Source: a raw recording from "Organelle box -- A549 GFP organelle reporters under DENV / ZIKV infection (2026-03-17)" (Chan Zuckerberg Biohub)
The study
Live A549 human lung adenocarcinoma cells, each well carrying one GFP-tagged marker (NPM1, H2BC21, ACTB, SLC3A2 or G3BP1), were imaged every 6 h in two uninfected wells, a Dengue-virus well and a Zika-virus well. The collection allows organelle markers to be compared with and without infection.

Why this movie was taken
It is one uninfected control field (well B3) of 18 filmed with the ACTB marker in wells A3 and B3; it was not chosen for what it shows. Left panel: GFP-tagged ACTB, a marker for the actin cytoskeleton, as a maximum projection that may not span the cells' whole depth. Right panel: label-free phase of the same field, one plane. Only 5 frames, at 0, 6, 12, 18 and 24 h after the first frame; cells can move, divide or detach unseen in between. No virus was added to this well; in infected wells virus went in a few hours before filming, dose not given. Spinning-disk confocal, 0.353 µm per pixel. Fluorescence is reduced in size, with gamma 0.7 and fixed contrast; the brightest parts can saturate. Bleaching, drift and focus are uncorrected. Fields of one well may overlap and are not independent replicates.

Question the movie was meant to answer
Without virus, what do the GFP-ACTB signal, cell shape and cell coverage look like over 24 h, as a baseline for the infected wells?

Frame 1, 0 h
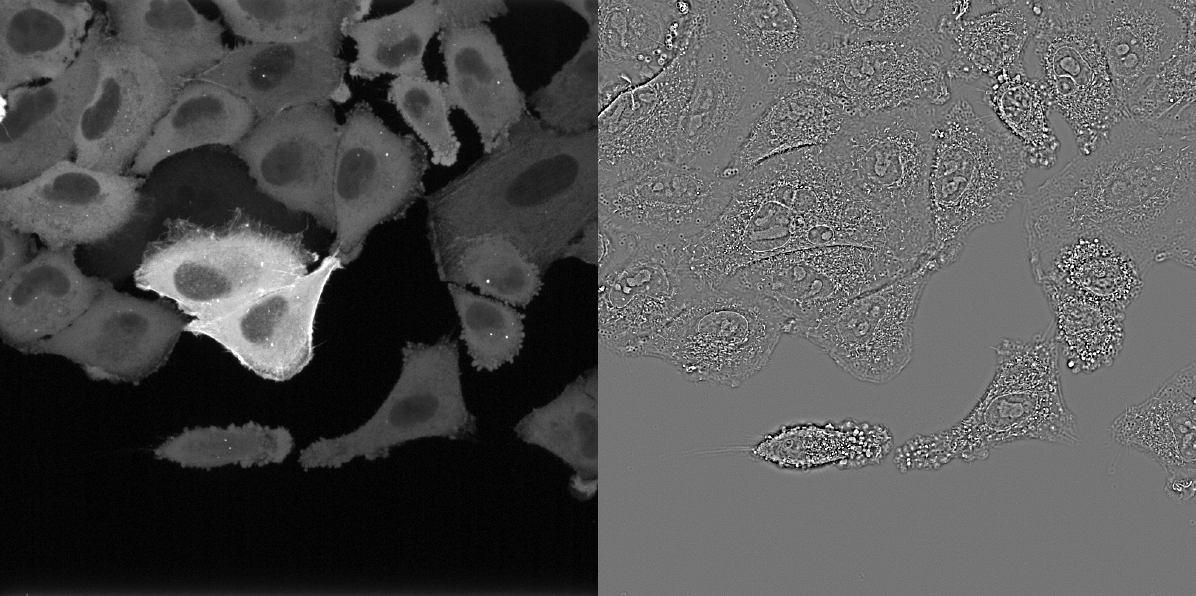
These A549 cells, an epithelial line from a lung adenocarcinoma, are a subconfluent sheet with free edges, each building its shape from beta-actin. Actin cycles between soluble monomers and filaments: branched networks push the membrane outward, bundles form spikes and stress fibres, and the myosin-loaded cortex contracts. GFP-ACTB reports both pools, so the even cytoplasmic haze is probably largely unpolymerised actin, while bright rims and fibres mark filaments. Nuclei look darker because they hold less actin.

At the start the sheet looks healthy: most cells are spread and touching, with nucleoli clear in phase, and about a third of the field is still cell-free. Two adjoining cells carry three to four times the typical tag level, and a neighbour only about a third of it. This probably reflects heritable differences in expression, and the bright pair may be sisters. The dim neighbour holds one large nucleus and several small ones, so nuclear irregularity predates the filming. The pair shows cortical bundles along smooth, concave edges, which suggests tension, and fine spikes where one overlaps the dim neighbour.

Outside the sheet, an elongated cell bears knobbly, bleb-like protrusions and trails thin fibres from its opposite end, probably retraction fibres from migration. Several other cells have similar edges, so blebbing here needs no virus. The later frames will test how far shape, actin and coverage drift without infection.

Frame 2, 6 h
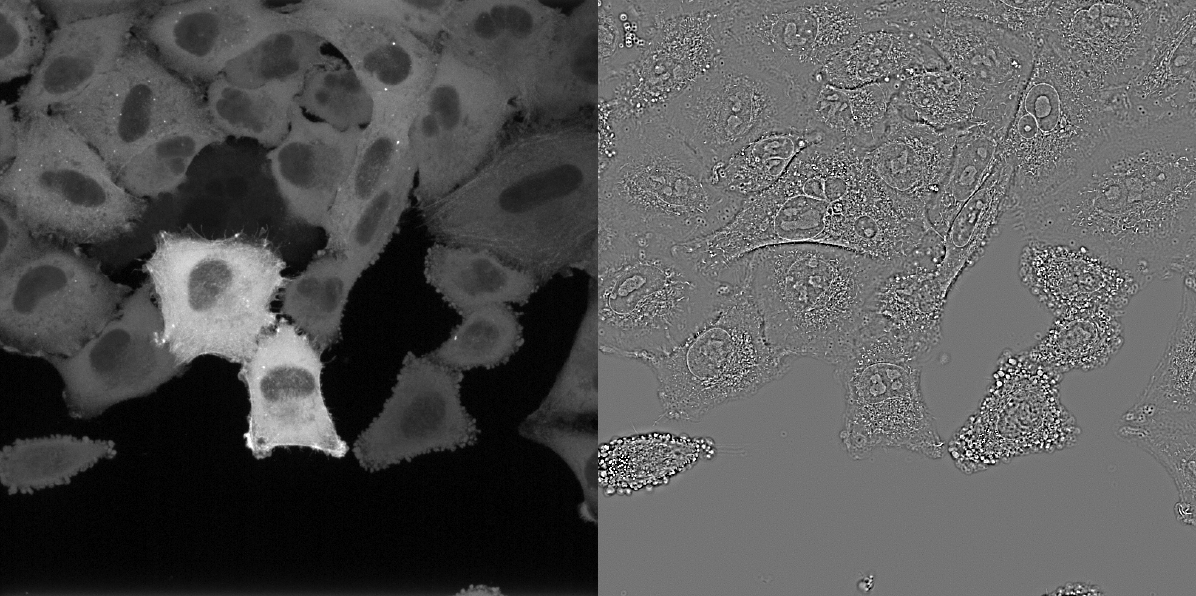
The sheet is rearranging by migration: cells trade contact area for new positions, and its edge moves into free space. The two high-expressing cells, which shared a long border, now touch only at a corner. The lower one has moved outward, with actin concentrated at two outer corners and a bundle spanning the concave edge between them, as expected of contractile actin strung between adhesions. The upper one has spread and lost its heavy lower bundle, but keeps spikes over the dim neighbour. Their GFP-ACTB stays high, so expression differences persist while filaments are remodelled.

Higher up, cells have closed much of the gap, and elongated nuclei at its margin suggest stretching or crowding.

If the isolated blebby cell is the same one, it has moved toward the side that bore fibres at 0 h, so my reading of those as a trailing end is doubtful, unless it reversed. Faint fibres now lie on the other side. Blebs persist, and no mitotic figure is visible.

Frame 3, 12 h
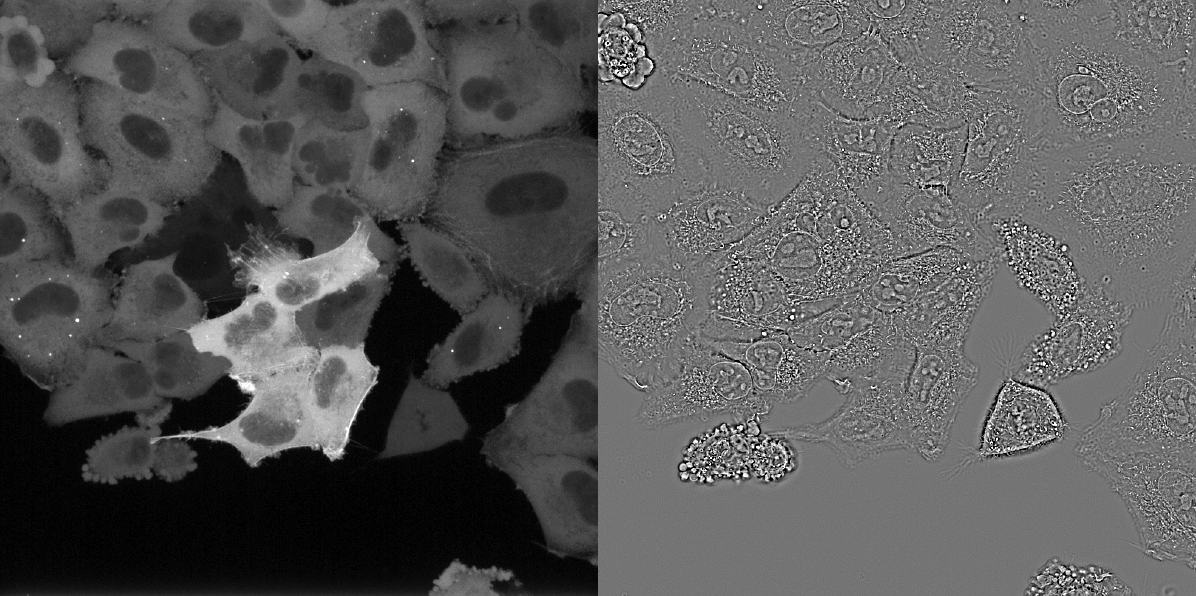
The sheet is growing by division as well as migration: four high-expressing cells now stand where there were two, so both probably divided unseen during these six hours. Their summed GFP-ACTB is almost what the pair held at 6 h, as expected if daughters shared their mothers' protein, and less expected if two bright strangers had arrived. All four keep strong GFP-ACTB, which supports heritable expression differences, although sisterhood of the original pair remains unproven. The daughters have already respread. One extends a fan of actin spikes over the dim neighbour, another draws out a thin process toward the blebby cells outside the sheet, and another carries a thick bundle along its free edge, probably under tension.

Nearby, a formerly blebby cell is now smooth and compact with retraction fibres around it. Its dark nuclear oval has gone, leaving a small irregular actin-poor patch, as expected if the nuclear envelope has broken down around condensed chromosomes, so it is probably in early mitosis.

Two blebby bodies, each apparently nucleated, now lie between the lone blebby cell's earlier positions, through either division or the arrival of a second cell. A cell at the sheet's far corner has rounded with large blebs but keeps an intact nuclear oval, so it is not in mid-mitosis; stress, early death or a passing bout of blebbing remain possible.

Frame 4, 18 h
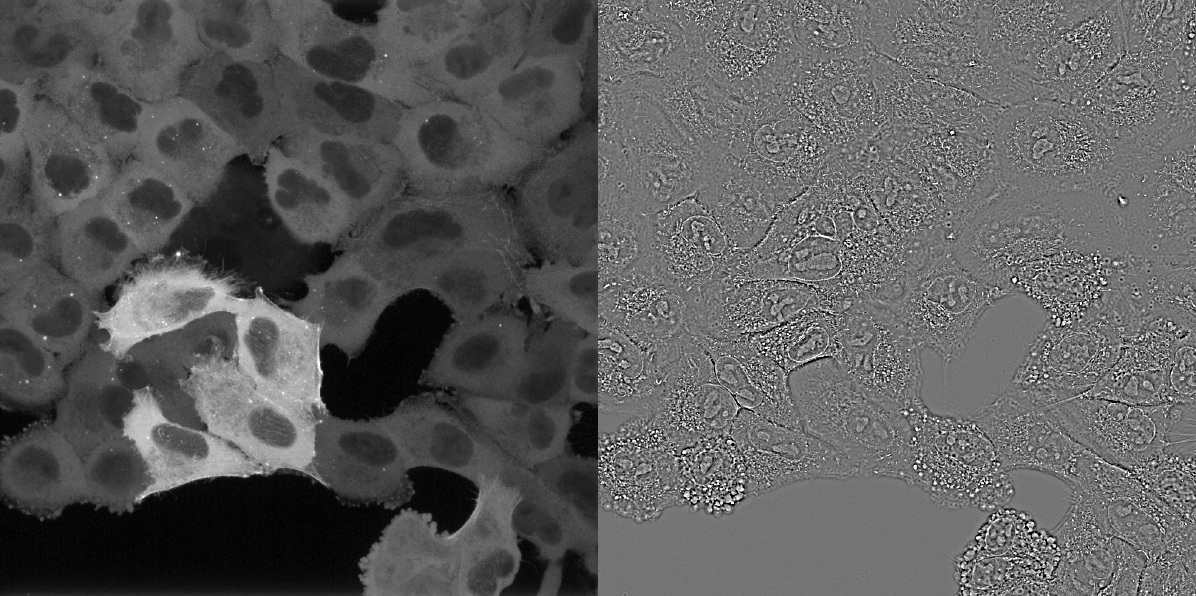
The sheet is closing its gaps by spreading and migration, and cells from outside the field are joining it. Cells from both sides now meet across the former channel, leaving an enclosed cell-free pocket, while the large opening beyond the sheet remains; cell-free area has fallen from about a fifth of the field to a tenth. A blebby cell group that was only entering at the field border now lies largely in view against the sheet. Beside it, a neighbour holds a strong bundle along its concave free edge, so such bundles are not peculiar to the four high-expressing cells. The smooth, probably mitotic cell is no longer recognisable; interphase cells occupy that region and may include its daughters, but the six-hour gap prevents tracing them.

The four high-expressing cells remain four, so none evidently divided again, and they have spread and separated around dimmer cells. One turns a broad fringe of spikes toward the dim neighbour. The thin process is gone, and bundles now line the free edges facing the pocket and the outer opening, probably carrying tension. Fine fibres cross two nuclei, probably stress fibres above or below them in the projection.

The two blebby bodies are probably the beaded, nucleated cells now joined to the sheet's edge, which favours viable cells over dying fragments. The blebbed corner cell is no longer identifiable; respreading, division or departure could explain that.

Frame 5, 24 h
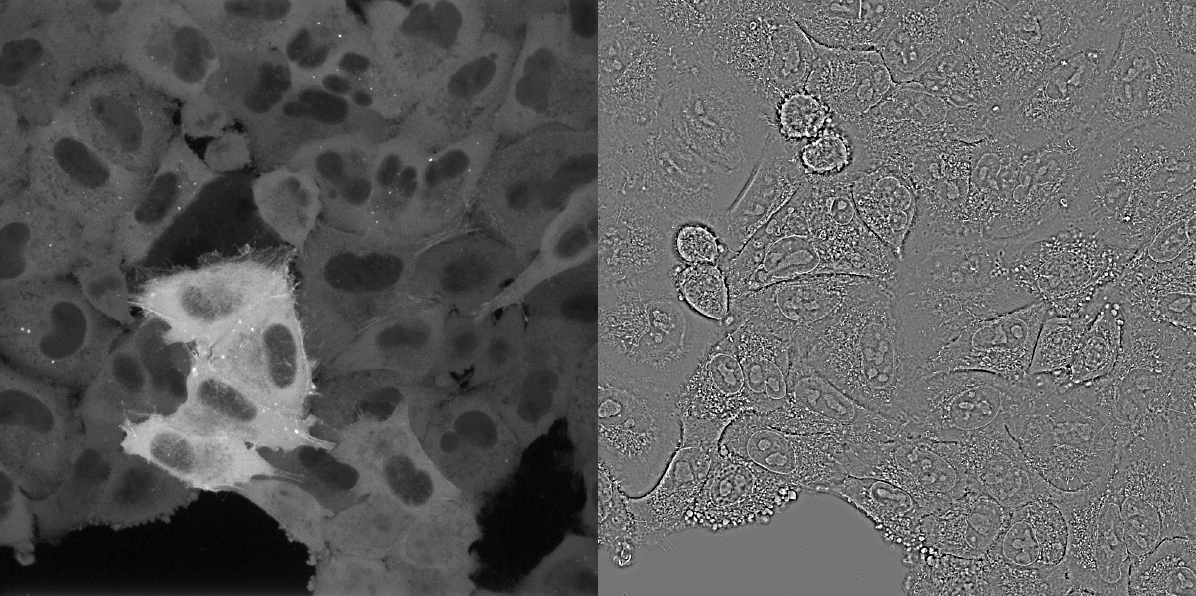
The sheet has nearly finished filling in by migration, spreading and arrivals, and it is still dividing. Neighbours have closed the enclosed pocket, and blebby-edged cells now occupy the place where a group had come in from outside the field, narrowing the outer opening; only about a twentieth of the field stays cell-free. Two pairs of small, rounded, phase-bright cells are probably newly divided daughters not yet respread; in one pair the nuclei are small and irregular, which fits recent mitosis, although rounding before detachment cannot be excluded.

The four high-expressing cells have not divided again and have drawn together. Where neighbours now meet them, the heavy edge bundles have given way to thinner rims, short spikes and tapered processes lying over dim cells. This fits bundles that bear tension mainly along free edges and are remodelled on contact.

One patch with no more GFP than bare substrate is covered in phase by at least one cell, with two overlapping nuclei, so almost no tag is made there: GFP-ACTB alone underestimates coverage. Blebs persist along the remaining free edge, and some nuclei are lobed or lie in unequal clusters. The uninfected baseline therefore includes blebbing, rounding, irregular nuclei and uneven GFP-ACTB, alongside increasing coverage.

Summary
These A549 cells form a sheet that fills free space by migrating, spreading and dividing, while each cell remodels its actin between a soluble pool, cortex, spikes and contractile bundles. At 0 h the sheet was subconfluent, with two high-expressing neighbours and several blebby cells at or beyond its edge. By 6 h the bright pair had nearly separated, and cells had closed much of one gap. By 12 h there were four bright cells holding about the same summed signal, so both had probably divided unseen, and a formerly blebby neighbour had turned smooth and probably entered mitosis. By 18 h the sheet had enclosed a cell-free pocket, the bright cells carried bundles along their free edges, probably under tension, and blebby cells from outside the field had come in. By 24 h the pocket was filled, those bundles had thinned where neighbours arrived, and two pairs of rounded cells were probably new daughters. Bright cells stayed at least three times as bright as typical cells, although their filaments were rebuilt between frames.

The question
The movie answers this partly. Without virus, GFP-ACTB remained a diffuse cytoplasmic signal with darker nuclei, bright edges, spikes and some fibres, and its level differed greatly between cells in all five frames. The typical level in other cells fell by only about 4%. Cell shapes ranged from flat and spread to elongated, blebby (0–24 h) and rounded (24 h). Cell-free area in phase fell from about 35% at 0 h to 29, 21, 11 and 5%, with arrivals from outside the field contributing. Two further uninfected fields, one in each well, fell from 36 to 5% and from 42 to 10%, so this filling is not peculiar to one field. Clear loss of cells was not seen, but six-hour gaps could hide deaths. Three fields still give little idea of the normal range, and none shows what infection changes.

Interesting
1. The probable mitotic cell at 12 h is smooth and still angular, with retraction fibres, whereas cells there were blebby at 6 h. Two other uninfected fields also hold smooth cells with a band- or patch-like chromosome shadow and fibres, some still tapered. Cells are known to stiffen as they enter mitosis [PMC7063569], which may suppress blebs before, or without, full rounding; the rounded pairs at 24 h are beaded again. I have moderate confidence in the link, but low confidence in the cause. Filming every few minutes with a DNA dye and a myosin reporter would test it.

2. Lobed nuclei and unequal nuclear clusters are present from 0 h, and conspicuous at 24 h. The dim neighbour already holds one large nucleus and several small ones at 0 h and keeps them, so light during this filming did not create that case. Chromosome missegregation in this cancer line, failed cytokinesis or crowding could explain the shapes; their cause is not shown. Lamin and DNA labels, with unilluminated control wells, would separate these.

3. Bright cells repeatedly extend spikes over the dim neighbour, which carries about a third of the typical tag. They may overlap all neighbours equally, with spikes merely easier to see above a dim cell. I think this is more likely than preference, because at 24 h bright cells also lay spikes and processes over other neighbours. Membrane dye, z-stacks and mixing with differently coloured actin reporters would test this.

